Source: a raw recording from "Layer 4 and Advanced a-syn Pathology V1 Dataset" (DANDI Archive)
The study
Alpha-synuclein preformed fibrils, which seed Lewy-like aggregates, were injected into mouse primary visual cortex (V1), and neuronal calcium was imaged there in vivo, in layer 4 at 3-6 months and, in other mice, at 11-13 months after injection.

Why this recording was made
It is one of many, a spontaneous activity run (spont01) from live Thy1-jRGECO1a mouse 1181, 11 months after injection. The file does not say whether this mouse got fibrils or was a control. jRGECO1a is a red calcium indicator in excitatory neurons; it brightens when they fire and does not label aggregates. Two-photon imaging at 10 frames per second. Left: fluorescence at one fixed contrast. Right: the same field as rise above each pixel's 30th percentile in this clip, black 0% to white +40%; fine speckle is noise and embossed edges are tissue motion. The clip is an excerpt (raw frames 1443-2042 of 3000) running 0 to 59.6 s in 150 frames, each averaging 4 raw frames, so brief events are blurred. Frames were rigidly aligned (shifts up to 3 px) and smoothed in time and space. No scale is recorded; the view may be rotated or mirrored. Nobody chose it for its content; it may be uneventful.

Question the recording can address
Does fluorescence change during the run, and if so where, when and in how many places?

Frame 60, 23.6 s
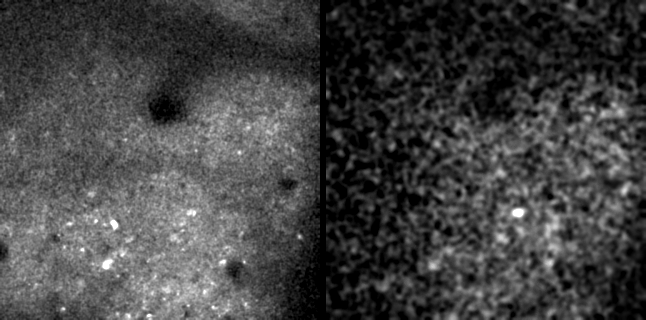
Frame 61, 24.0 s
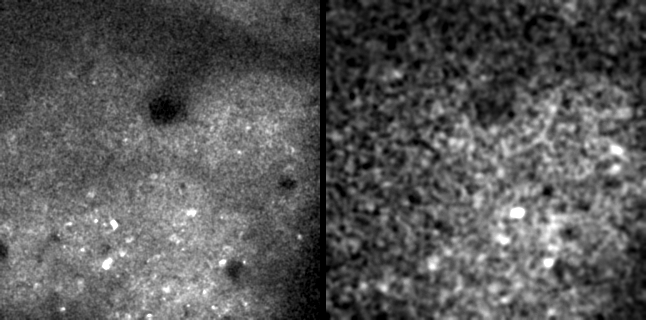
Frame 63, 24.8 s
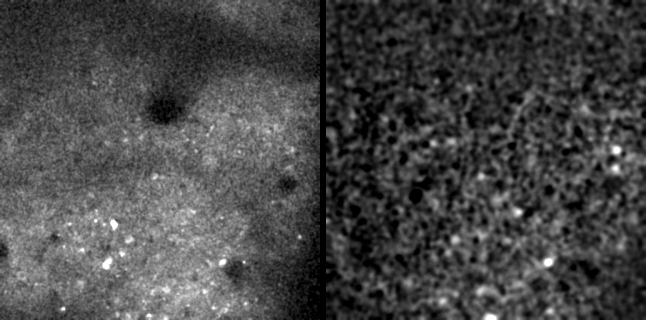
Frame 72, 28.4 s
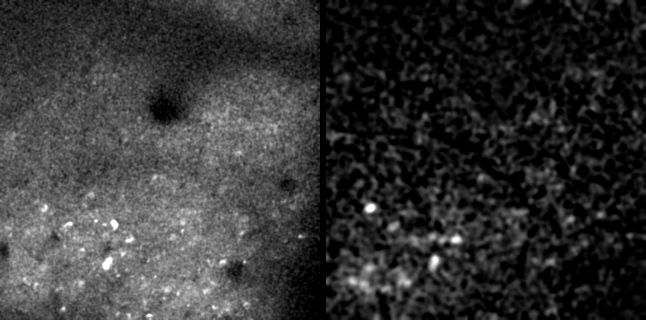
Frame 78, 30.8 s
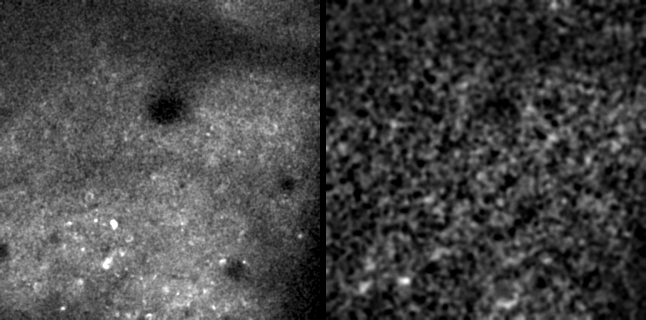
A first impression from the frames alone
The same small set of processes is recruited in the two lopsided bursts, about 26 s apart. Seen: the two-spot structure that leads at 23.6-24.0 s is raised again, more weakly, at the same place in the close-ups at 49.2-49.6 s. The notes treat it as a single event. The spot beside the lower vessel is strong both times, a cluster-side punctum is up at 24.8 s and again at 49.2-49.6 s, and the neuropil gradient favours the same flank. The steady puncta hold. Inference: one input or local ensemble may drive a fixed group of neurites, a repeating motif rather than a random wave. Repeated refocusing to the same depth is the alternative.

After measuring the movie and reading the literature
Two similar bursts, only partly the same spots
In one minute of mouse visual cortex, 3 of 13 calcium waves favoured the same side of the view and one bright spot rose in all three, but whether a fixed small group of spots lights up together cannot be settled from this clip.

The decisive test, unaveraged traces over all 3000 raw frames, could not be run here, so whether a small fixed set of processes is recruited stays open.

What repeats is the broad wave. Of 13 neuropil waves, three (9.2-9.6, 24.0 and 49.6 s) favour the right/lower-right side, with map correlations of 0.76-0.89; waves of similar mean size at 30.8 and 47.2 s do not match (0.39 and 0.19 with burst 1). The first reader listed two. Removing each region's average gain cuts the burst-to-burst match to 0.58, so part is fixed regional responsiveness.

The two-spot structure repeats in place: about 55% then 22% for the upper spot, 27% then 16% for the lower. The upper spot exceeds z 2 in all three right-sided waves and in 4 of 10 others; the lower in 2 of 3 and 2 of 10. Focus and motion proxies explain 8% of the upper spot. Regressing them leaves its burst-1 rise at z 8.4 but its burst-2 rise at only 2.0, or 0.9 with the field mean included. The return may therefore be little more than the wave itself.

The other members are weaker. The spot by the lower vessel peaks nine times and follows the whole field. The strong cluster-side spot at 49.6 s was flat in burst 1 and is unrelated (r 0.02) to the punctum up at 24.8 s, which rises in most waves.

Blind detection is mixed. Across 197 spots the burst patterns correlate at 0.08 (p 0.13), and overlap is near chance at two of three thresholds and below it at the strictest. But in the right flank 9 spots overlap where 5.3 are expected at one threshold, and four spots join all three right-sided waves (null 1.2, p 0.03). Some hand-picked pairs keep correlations after the wave is removed. The test had 90% power for eight shared sites and only 20-58% for two to five: a large motif is unlikely, a small one is not excluded.

The processing (four-frame averaging, temporal smoothing, 8-bit saturation, percentile baseline) blurs order within about a second and clips bright puncta, but would not by itself create matching events 26 s apart. A one-minute excerpt with three such waves is too short to establish a motif.

My reading is ordinary: coherent neuropil waves with mostly varying participants; their cause is untested. PMC5519560 reports coherent V1 neuropil with weakly correlated cells. No source paper was found. Nothing here bears on alpha-synuclein, because the mouse's treatment is unknown.

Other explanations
1. Small fixed group (2-5 sites) recruited with this wave type. For: the AGAINST items above. Against: the cluster-side spots differ, V and A2 are unrelated (r 0.07), and five of the seven strongest burst-1 sites do not return. The pattern test has only 20-58% power here. About 20%.
2. Large fixed ensemble (8 or more of the detected spots). Against: pattern r 0.08, where the test had 90% power for 8. About 3%.
3. A1 and A2 as one neuron or coupled cells. For: A2 waves are all A1 waves. Against: unequal sizes and different timing at 20-21.6 s. About 10%.
4. Refocusing or motion. Against: residual shifts at most 0.4 px; steady puncta at 1.05 and 1.015 of mean (sd 0.07); proxies explain 8% of A1 and 16% of A2. For: with those proxies regressed A1 in burst 2 falls to z 2.0, and with field mean too to 0.9 (burst 1 stays at 4.8); V (35%) and P63 (32%) are more exposed. About 7%.
5. Neuropil bleed-through: A1's r with the gradient exceeds all 400 background pixels (maximum 0.42), so unlikely alone for A1.

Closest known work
Nearest: PMC5519560 (passages read): V1 neuropil is highly coherent over at least 200 um while cell-to-cell correlations are near zero. Same: shared neuropil signal, weakly related cells. Differs: gratings, OGB/GCaMP6s, no fibrils. Left as new: only three similar right-sided maps in one minute of one mouse.
PMC8376248 (passages read): ensembles recur in mouse V1, some for weeks. Same: the idea proposed here. Differs: many identified somata; here no group is demonstrated.
PMC5955878 (passages read): which V1 neurons take part changes between absence seizures in stargazer mice. Same: variable membership. Differs: seizures with suppressed activity.
PMC8643497 (passages read): striatal fibril seeding raised spontaneous activity in somatosensory cortex; pair correlations rose during whisking, not at rest. Differs: region; no burst-to-burst membership test in the passages read.
PMC6181368 (not opened; search text only): Thy1-jRGECO1a mouse lines.

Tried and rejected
Decisive tests that could not be run: unaveraged 10 Hz traces over all 3000 raw frames against shifted data, and an axial-position estimate from a z-stack; also no eye or movement records. Burst-1 sites measured in other waves: mean z in burst 2 -0.08, but many of the 88 sites are near threshold and probably noise. Dark level or dim tiles as the source of the gradient: map r stays 0.82-0.86. Absolute dF maps: uninformative (unrelated waves correlate at 0.72-0.79). My first power test was too generous because it added sites to the existing correlation; replaced in a check. My z>2 overlap of 1 was too strict to count the sites in question.

